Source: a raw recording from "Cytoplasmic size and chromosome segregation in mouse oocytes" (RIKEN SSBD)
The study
The authors artificially halve or double the cytoplasm of mouse oocytes, film controls alongside, and test whether cytoplasmic size affects the spindle, which has no centrosomes, and chromosome segregation in meiosis I.

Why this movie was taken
It is one of many recordings made to compare oocytes of different cytoplasmic size. Whether this oocyte was halved, doubled or a control was not recorded, nor was the stage at the first frame. Left: confocal fluorescence, a maximum projection of 11 planes 4 µm apart, so depth is lost. Green (EGFP channel) is probably spindle microtubules and magenta (mCherry channel) probably chromosomes; both are inferred, as the archive names no markers. Right: transmitted light, middle plane only. The original scale is 0.119 µm per pixel, each field 53 µm wide, so the whole cell may not be in view. 200 frames about 5.03 min apart, 0 to 1000 min; 15 are missing and black. Jumps of the whole field are probably the microscope re-centring. Images are smoothed, gamma 0.8, with one fixed contrast per channel; bleaching is uncorrected. The recording was not chosen for what it shows and may be uneventful.

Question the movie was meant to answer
How do the spindle and chromosomes behave over time in this oocyte, and does that depend on cytoplasmic size?

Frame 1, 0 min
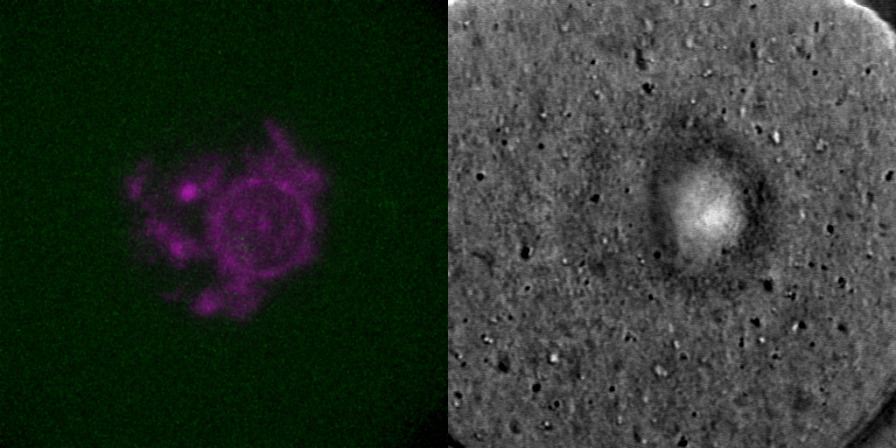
This cell is a fully grown mouse oocyte, probably still in prophase I with its germinal vesicle (the large nucleus) intact. Its chromatin spreads over a region about 23 µm wide and forms a ring around the nucleolus, with brighter clumps beside it that are probably heterochromatin. Transmitted light shows the nucleolus as a round body. This surrounded-nucleolus arrangement is typical of transcriptionally silent oocytes competent to resume meiosis. The presumed microtubule marker is faint and diffuse, with no spindle or asters, so tubulin is probably mostly unassembled or in a network too fine to resolve. The nuclear envelope is unlabelled, so I cannot exclude that breakdown is about to start.

In other mouse oocytes, rising CDK1 activity dissolves the envelope and condenses the bivalents. Microtubules then grow around the chromosomes from many acentriolar organizing centres, and motors sort them into a bipolar spindle. Bivalents align over hours, anaphase splits homologues, and the spindle's move to the cortex makes the polar body small.

The experiment asks whether cytoplasmic volume, which sets the supply of spindle components and dilutes chromosome-derived signals, including the checkpoint's, alters this. The cell edge cuts the field's corners, suggesting a diameter well above 53 µm, but this does not establish halved, doubled or control.

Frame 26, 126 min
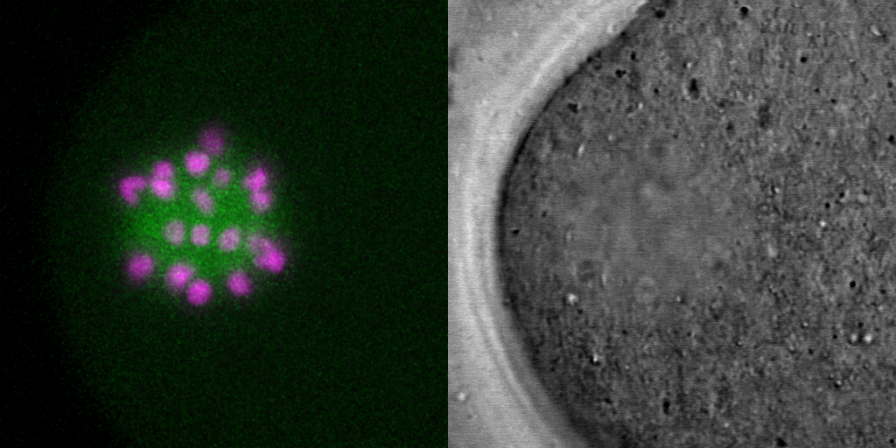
The oocyte resumes meiosis and builds a spindle around its chromosomes, but no bipolar axis is clear yet. The germinal vesicle, about 25 µm across, still has a sharp outline and a nucleolus at 5 and 15 min in transmitted light; both are gone by 20 min. Envelope breakdown therefore falls between 15 and 20 min, presumably as CDK1 activity rose, and the chromatin is already condensing into threads. It gathers into a tight cluster at 40 min and resolves into separate bivalents by 60 min.

The presumed microtubules, barely detectable at 40 min, fill the cluster by 60 min and then expand into a ball. Bivalents spread from about 16 to 20 µm across, many around its margin. This matches the chromosome belt in other mouse oocytes, where growing microtubules and kinesins push chromosome arms outward; those over the centre may lie above or below the ball. Growth slows after 106 min.

Between 95 and 126 min the cluster's centre comes from about 27 to 18 µm from the nearest cell edge, which is now on the opposite side, and its outermost bivalents lie about 8 µm from it. It may have moved through the cytoplasm, or the cell may have rotated.

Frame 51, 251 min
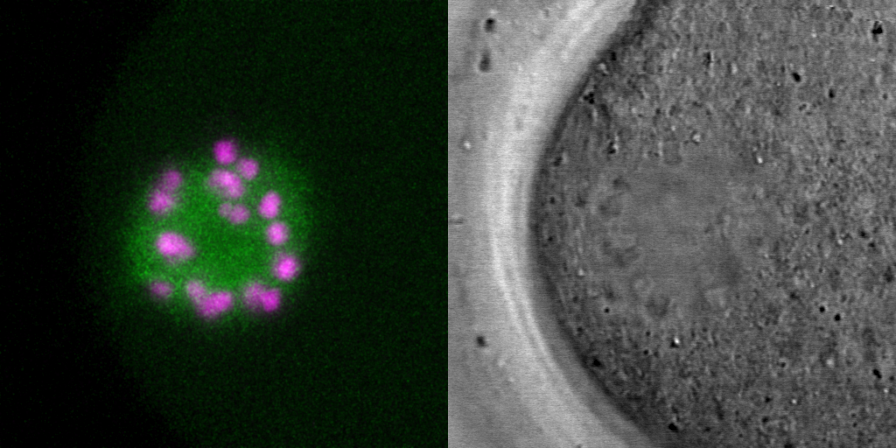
The oocyte is still in prometaphase, and its microtubule ball is probably now becoming bipolar. From 126 to 211 min the presumed microtubules stay in a ball about as wide as the chromosome cluster, while bivalents keep shifting over and around it. By 231 min microtubules extend well past the bivalents on the side facing the nearest cortex. At 251 min they project on opposite sides of an open ring of bivalents about 18–20 µm across, with microtubules filling its middle.

This fits the chromosome belt, now viewed partly end-on around a spindle tilted to the imaging plane. Motors such as kinesin-5 are probably sliding antiparallel microtubules apart, extending the poles beyond the belt. Because depth is lost, rotation of an already elongated spindle could give the same change.

No compact metaphase plate or homologue separation is visible. The bivalents remain about 8 µm from the nearest cell edge, so there is no clear sign of migration toward it.

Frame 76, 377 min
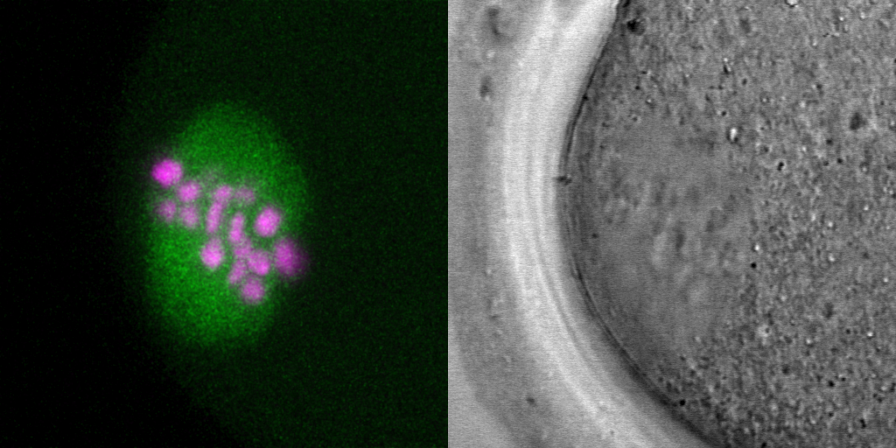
The oocyte now has a clearly bipolar spindle and is in late prometaphase or early metaphase I. The spindle turns side-on by 271–291 min, supporting the earlier belt interpretation, and lengthens from about 25 to 28–29 µm by 312–337 min, then plateaus. Microtubule sliding and growth at the poles are probably now balanced by disassembly; some of the apparent lengthening could be loss of tilt. Its blunt ends suit poles built without centrosomes.

Bivalents gather across the equator, most tightly at 337 min, but are looser again by 377 min. Bivalents may still be moving along the spindle, or the plate may have tilted. Several lie elongated along the spindle axis, as expected if opposing kinetochore pulls stretch them. No homologues separate.

The spindle centre moves from about 17 to 13 µm from the nearest cortex, its long axis roughly parallel to the cell edge. In other mouse oocytes, actin usually drives migration pole-first, so this sideways approach could instead be drift or cell rotation.

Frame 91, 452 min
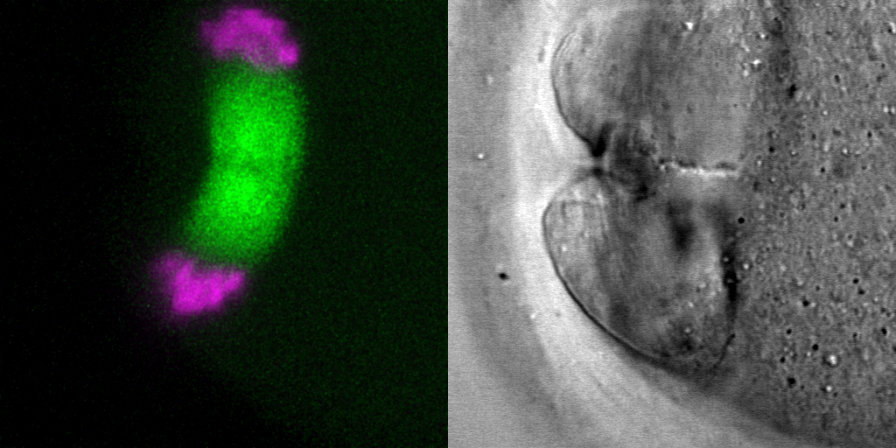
The oocyte has entered anaphase I and is starting to divide. Up to 422 min the spindle rocks, showing the belt of bivalents obliquely or side-on, so the looser plate at 377 min was probably largely tilt. At 432 min the belt breaks into many smaller bodies within an intact barrel, probably homologues just coming apart, and by 437 min two sets stand 18 µm apart. Presumably the checkpoint was satisfied and APC/C released separase, which cut arm cohesin.

Microtubules still extend poleward of both sets at 437 min but not at 442 min, so the chromosomes have reached the poles. The sets are about 23 µm apart at 442 min, 28 at 447 and 30 at 452, while the microtubules between them lengthen. Spindle elongation, probably by antiparallel sliding, therefore drives this phase, and it is already slowing. Those microtubules narrow and brighten, suggesting denser bundling, and no lagging chromosomes are visible. By 452 min the chromosomes pack into compact masses.

The cortex is smooth at 432 min but furrows opposite the midzone by 437 min and bulges beside both sets by 442 min. Probably chromosome-derived Ran signals remodel cortical actin, while midzone signals activate RhoA. With the spindle still parallel to the cortex, it is unclear which set the polar body will take.

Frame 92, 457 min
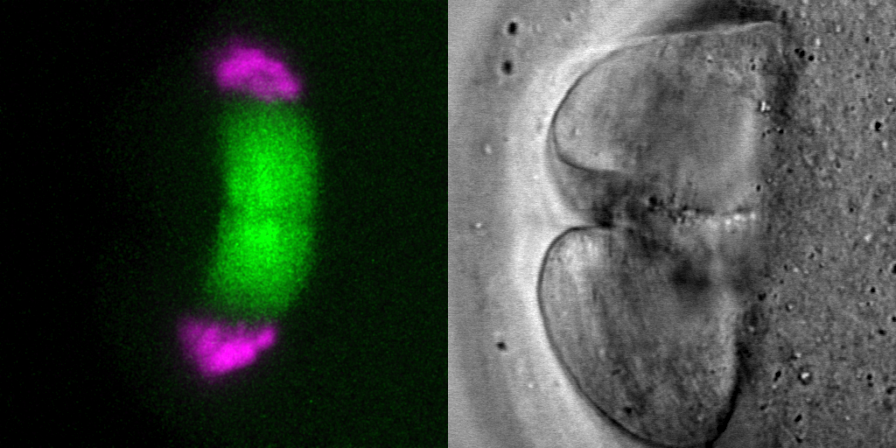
The oocyte continues anaphase I by elongating its spindle, while the cortex beside each chromosome set bulges further. Homologue masses move from about 30 to 32–33 µm apart in 5 min, about half the pace of 437–447 min, so elongation is slowing. The presumed microtubules between them lengthen a little without thinning noticeably, so antiparallel sliding, probably with continued polymerization, remains the likely driver.

A thin dark line crosses the midzone, clearer than before, and refractile granules line up there in transmitted light. The line probably marks the antiparallel overlap, where dense crosslinkers can exclude the marker.

Both clear lobes extend roughly 1–2 µm outward relative to the spindle, and each appears to hold one chromosome set. Their lack of granules fits actin-rich cortex excluding organelles, probably under Ran control. The cleft deepens mainly because the lobes grow; its base has not clearly advanced. In mouse meiosis II, a parallel spindle raises two such protrusions, and one retracts as the spindle rotates (PMC8448345); in meiosis I the spindle normally migrates pole-first, and a parallel start is disputed (PMC6168559). Here the spindle did start parallel, and neither bulge has won.

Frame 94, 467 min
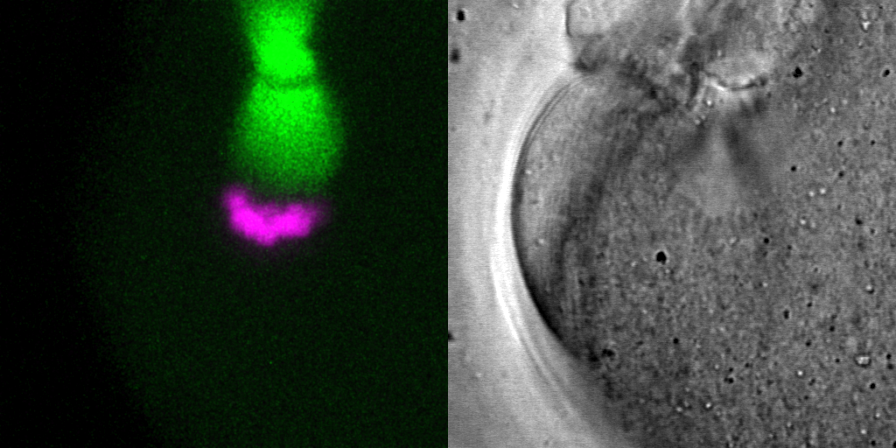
The oocyte is probably breaking the symmetry between its two bulges and beginning to pinch the spindle in cytokinesis. Granular cytoplasm invades the lower lobe by 462 min and surrounds its chromosome set by 467 min, leaving a clear rim mainly along the cortex. That set now sits more than 20 µm from the cell edge, up from about 12–13 µm, so it will probably stay in the egg. The other lobe remains clear at 462 min and is the likely polar body, though its chromosomes have left view by 467 min.

The curved spindle straightens as it apparently rotates toward perpendicular to the cortex. In mouse meiosis II, unequal cortical actin and furrow contraction rotate parallel spindles; a similar imbalance may act here.

The spindle's waist narrows from about 11 to 7 µm and its microtubules brighten, consistent with a RhoA-driven actomyosin ring compacting them around the dark overlap line. The visible half-spindle lengthens only about 1 µm by 462 min, then barely changes, so elongation is slowing as constriction takes over.

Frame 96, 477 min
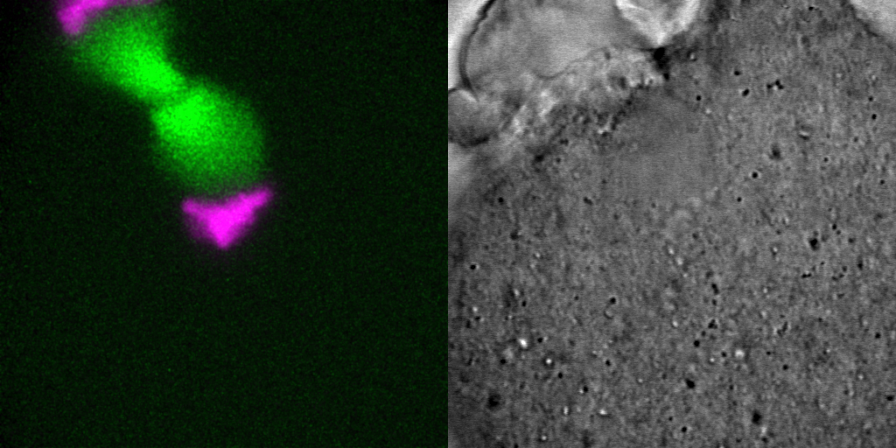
The oocyte has settled which bulge becomes the polar body, and cytokinesis is closing around the spindle. By 477 min one chromosome set lies inside the clear upper lobe, confirming it as the nascent polar body. The other set lies deep in granular cytoplasm. The clear rim of the losing lobe thins to a sliver by 472 min, probably as its actin-rich cap disassembles once its chromosomes, and their Ran signal, are far from the cortex.

The spindle now lies nearly perpendicular to the egg–polar body boundary, its waist within the granule-lined cleft, completing the likely rotation. The waist narrows from about 7 to 4–5 µm, mostly by 472 min, consistent with actomyosin ring contraction; microtubules still cross it, so the cells have not separated.

The egg half-spindle stays about 16 µm long, so anaphase elongation there has apparently stopped. Its chromosomes pack from a crescent into a wedge pointing away from the midzone, probably as kinetochores converge poleward with arms trailing at the sides.

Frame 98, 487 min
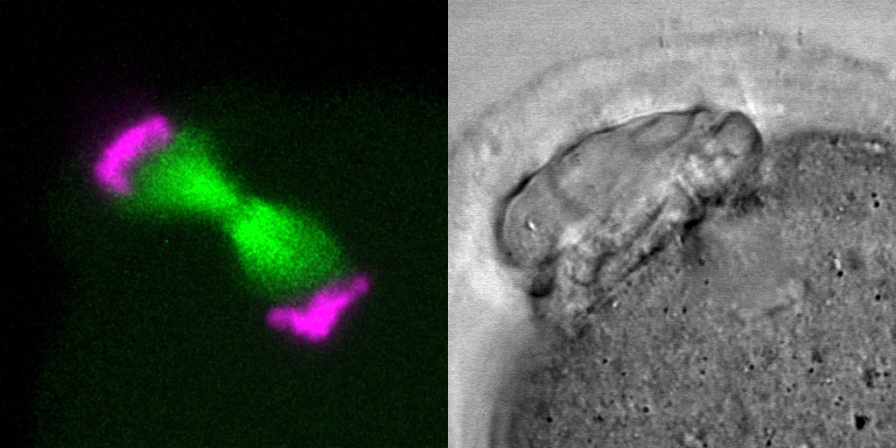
The oocyte is still in cytokinesis, probably late anaphase or telophase I, with its spindle no longer lengthening. The chromosome sets stay about 28–29 µm apart at 482 and 487 min, below the 32–33 µm at 457 min. The spindle may have shortened slightly, but its bend at the waist or a tilt in depth could also reduce this distance.

The waist narrows slowly, from about 4–5 to 3–4 µm, so the contractile ring is probably now working against a dense microtubule bundle. Microtubules still cross on both sides of the dark overlap line, so abscission has not occurred.

The polar body, now wholly in view, is a clear cap about 33 µm wide with granules crowded at its base. Its chromosomes form a curved bar along the outer cortex in projection, as expected if spindle elongation pushed them there. The egg's set opens from a wedge into a broader, uneven bar, so the earlier wedge may have been partly viewing angle rather than kinetochore convergence.

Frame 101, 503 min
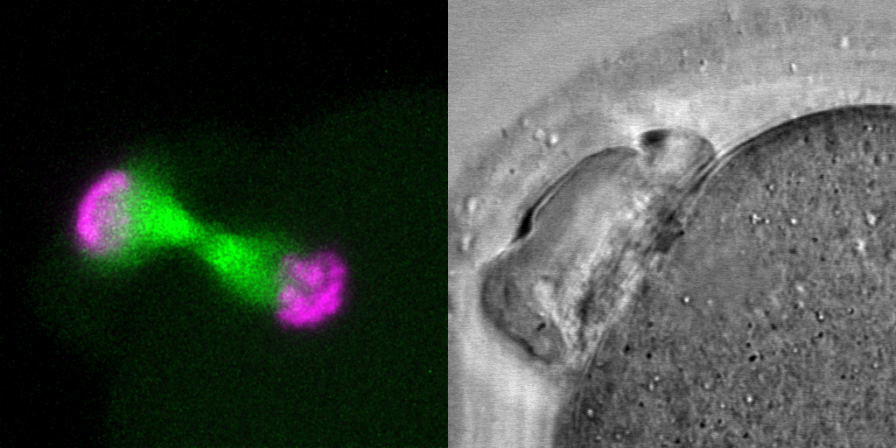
The oocyte is nearing the end of cytokinesis, probably in telophase I, as its anaphase spindle becomes a narrower central bundle. The waist tightens from about 3–4 to 2–3 µm, and the egg half-spindle slims from roughly 12 to 6–7 µm across. Outer microtubules are probably depolymerizing as CDK1 activity stays low, while crosslinked midzone microtubules persist. They still reach the waist from both sides, so abscission is not evident.

The chromosome sets come to lie about 26 µm apart, down from 28–29, even as the spindle straightens, so bending does not explain the shortening. Tilt probably contributes: the polar body's bar becomes a crescent with a fainter inner face, and the egg's bar opens into a rounded cluster with gaps, suggesting oblique views. True shortening or loosening of the egg chromosomes remains possible.

The egg surface rounds up beside the polar body, whose margin pinches into a small lobe by 497 min, probably as cortical contraction reshapes the base. Granules remain concentrated at the boundary.

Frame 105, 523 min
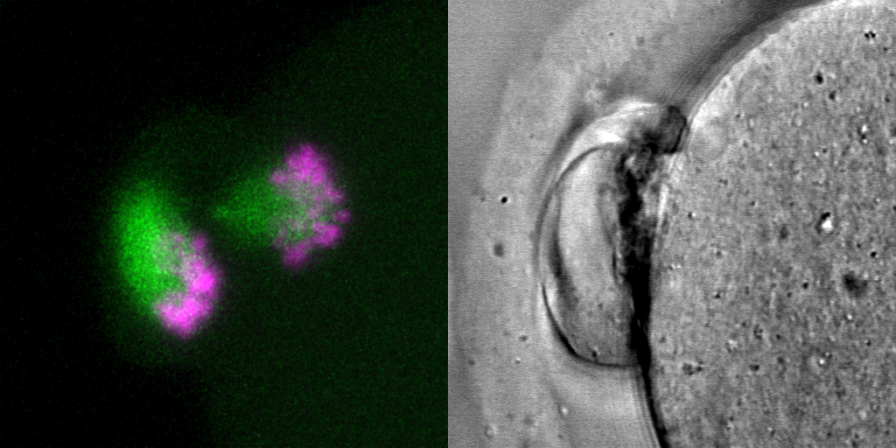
The oocyte has apparently lost its microtubule bridge to the polar body and is heading from meiosis I toward meiosis II. The central bundle thins to a thread by 513 min, is nearly interrupted at the overlap line by 518 min, and leaves a clear gap by 523 min. Severing or depolymerization would both fit; membrane abscission remains unproven, although the granules and a dark boundary now mark the polar body's base.

The sets approach from about 26 to 17 µm apart. The egg's half-spindle shortens and dims, while the polar body's chromosomes swing from the outer cortex to the egg-facing side, with bright microtubules now behind them. The released half-spindle probably pivoted, perhaps with new growth on the cortical side; whole-cell rotation alters the view.

The egg's chromosomes stay condensed but loosen into a ragged mass spanning 15 µm, up from 9, with microtubules reaching among them. This supports true loosening over tilt alone. Probably rising CDK1 activity is already prompting meiosis II spindle assembly, without an interphase.

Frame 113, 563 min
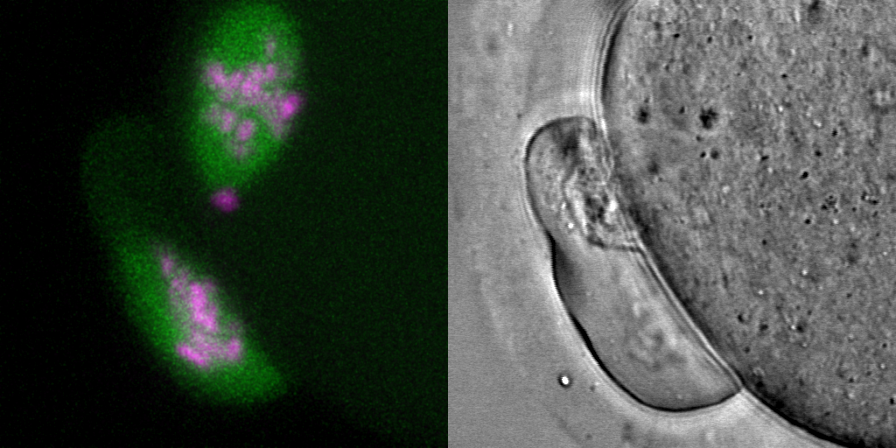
The egg has built a bipolar meiosis II spindle without visible chromosome decondensation, supporting direct entry from meiosis I. Between 528 and 548 min, its tapered half-spindle becomes a microtubule ball with condensed chromosomes, presumably dyads, scattered through and around it. By 558 min it is an elongated, blunt-ended barrel about 23 µm long and 12 µm wide, lying side-on near the cortex. Most dyads move toward its middle, but no tight plate has formed. Assembly takes far less time than in meiosis I, probably because CDK1 rises quickly and remnant microtubules can be reorganized by sliding motors.

One chromosome-sized body lies just beyond the pole nearer the polar body at 558 and 563 min, probably an unaligned dyad, although a chromosome fragment is possible.

The polar body's chromosomes loosen into clumps while its bright microtubules spread into a dimmer, broad signal, suggesting partial disassembly rather than an organized spindle. The body lengthens along the egg, and a sharp boundary separates its granular and clear regions; a fold or a partition could explain this.

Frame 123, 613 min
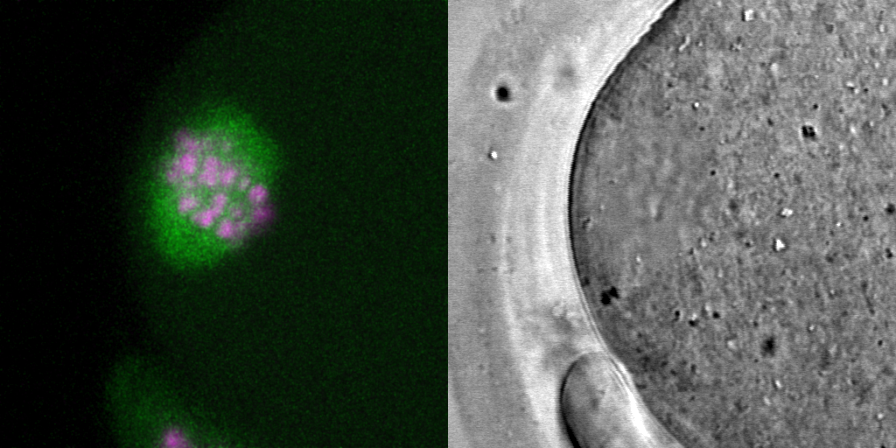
The egg is in prometaphase II, refining its spindle and gathering dyads into an equatorial belt. The outlying body stays just beyond the pole through 588 min. At 593 min it is dimmer and at the pole's tip, about 10 µm from the plate, and at 598 min it is no longer separate. It was probably an unaligned dyad that congressed, but covering 10 µm in 5 min would be fast, so leaving the imaged depth or overlap in projection remains possible. Dyads alternate between ringlike and bandlike views as the spindle rocks; the belt is more compact by 598–613 min, but still about 7–8 µm thick.

The barrel goes from about 22 to 20 µm long and looks broader, through pole focusing or tilt. It stays beneath the cortex in a granule-free zone, roughly parallel to it, as in other mouse eggs.

The centres of the spindle and polar-body chromosomes separate from about 27 to 39 µm between 578 and 603 min, then the gap partly closes by 613 min. Either the spindle moves along the cortex and back or the polar body slips. The polar body's chromosomes disperse into condensed clumps without a clear spindle. Granular material lies outside its lobe by 598 min, suggesting a separate fragment rather than an internal partition.

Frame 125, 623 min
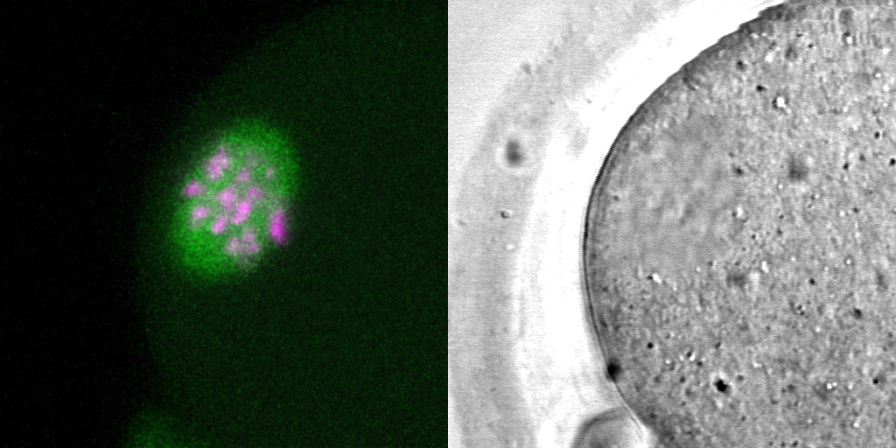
The egg remains in prometaphase II, with its spindle probably tilting rather than losing chromosome alignment. The oblique belt of dyads seen at 613 min opens by 618 min into a rosette about 13 by 15 µm across, as the microtubule outline shortens from about 20 to 17–18 µm. It appears longer again at 623 min, when dyads still overlie much of its area. A belt turned toward end-on view would look this way, although depth is lost and some dyads may still be scattered along the spindle. Most are now resolved as compact, separate bodies, so the chromosomes remain condensed and show no anaphase movement.

One bright body sits on the rim facing the egg interior at 613 and 623 min, probably a peripheral dyad or overlapping dyads.

The spindle keeps its position beneath the cortex, with the chromosomes' centre about 11 µm from the edge. Its distance from the polar body's near end grows from about 25 to 28 µm, regaining part of the gap that had closed since 603 min; gliding of the spindle along the cortex would do this, but cell rotation could contribute.

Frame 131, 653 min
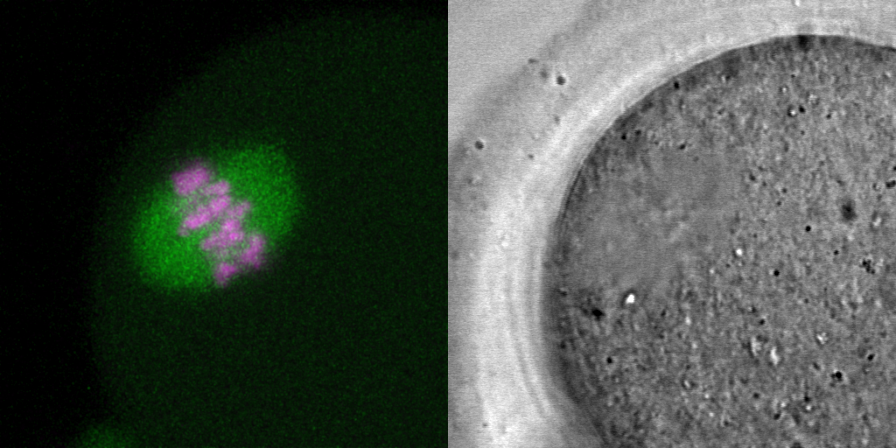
The egg has aligned its chromosomes across the spindle and is probably entering metaphase II. Between 628 and 638 min the dyads form a rosette within a rounder microtubule outline about 16 µm across, with up to about 20 separate bodies, close to the 20 dyads expected in a mouse egg. From 643 min the spindle elongates in projection, and by 653 min it is a barrel about 22–23 µm long with a belt about 14 µm wide and 5–6 µm thick. This supports tilting as the explanation for the earlier rosette, since gathering scattered dyads need not change the outline this way.

Several chromosomes now lie lengthwise along the spindle, probably pulled by sister kinetochores attached to opposite poles. No outlier remains beyond the belt, so the peripheral body seen at 623 min was probably part of a tilted plate. Sister chromatids have not separated.

The spindle stays beneath the cortex, slightly oblique to it. Mouse eggs normally arrest here, with Emi2 restraining APC/C until fertilization.

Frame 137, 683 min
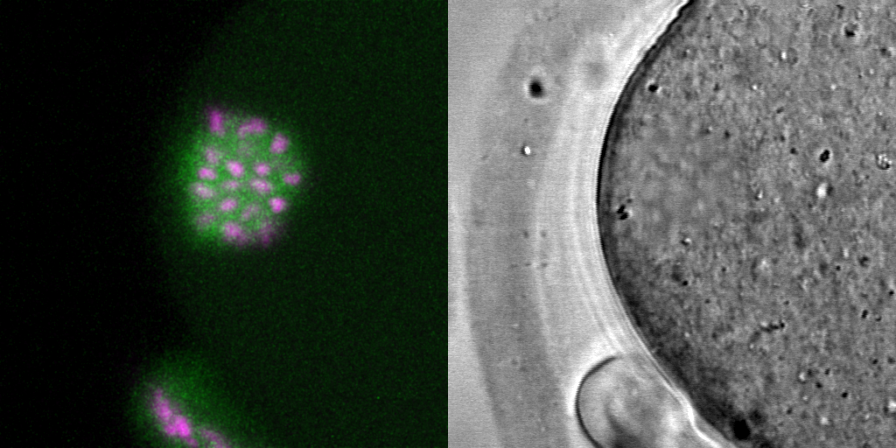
The egg holds its chromosomes in a metaphase II plate while the spindle turns almost end-on. At 658 min the belt opens into a disc of dyads with microtubules still projecting on two sides, and by 678 min those flanks lie almost entirely over and under the plate. In transmitted light, spots matching this chromosome pattern appear in the middle plane, so the plate now lies nearly parallel to it. This strongly supports tilting over lost alignment.

About 18–20 separate bodies fill a disc roughly 15 µm across, centre included, consistent with a complete or nearly complete set of dyads. They are spaced about 3 µm apart with microtubules between them, probably kinetochore fibres and overlapping interpolar bundles. Sisters show no separation, as expected if Emi2 is holding arrest.

The spindle stays beneath and parallel to the nearby cortex. The near end of the polar body comes from about 28 µm at 653 min to 20–22 µm from the chromosomes by 678–683 min, so the earlier separation has reversed. The spindle has probably moved back along the cortex as it turned, although whole-cell rolling could contribute to both.

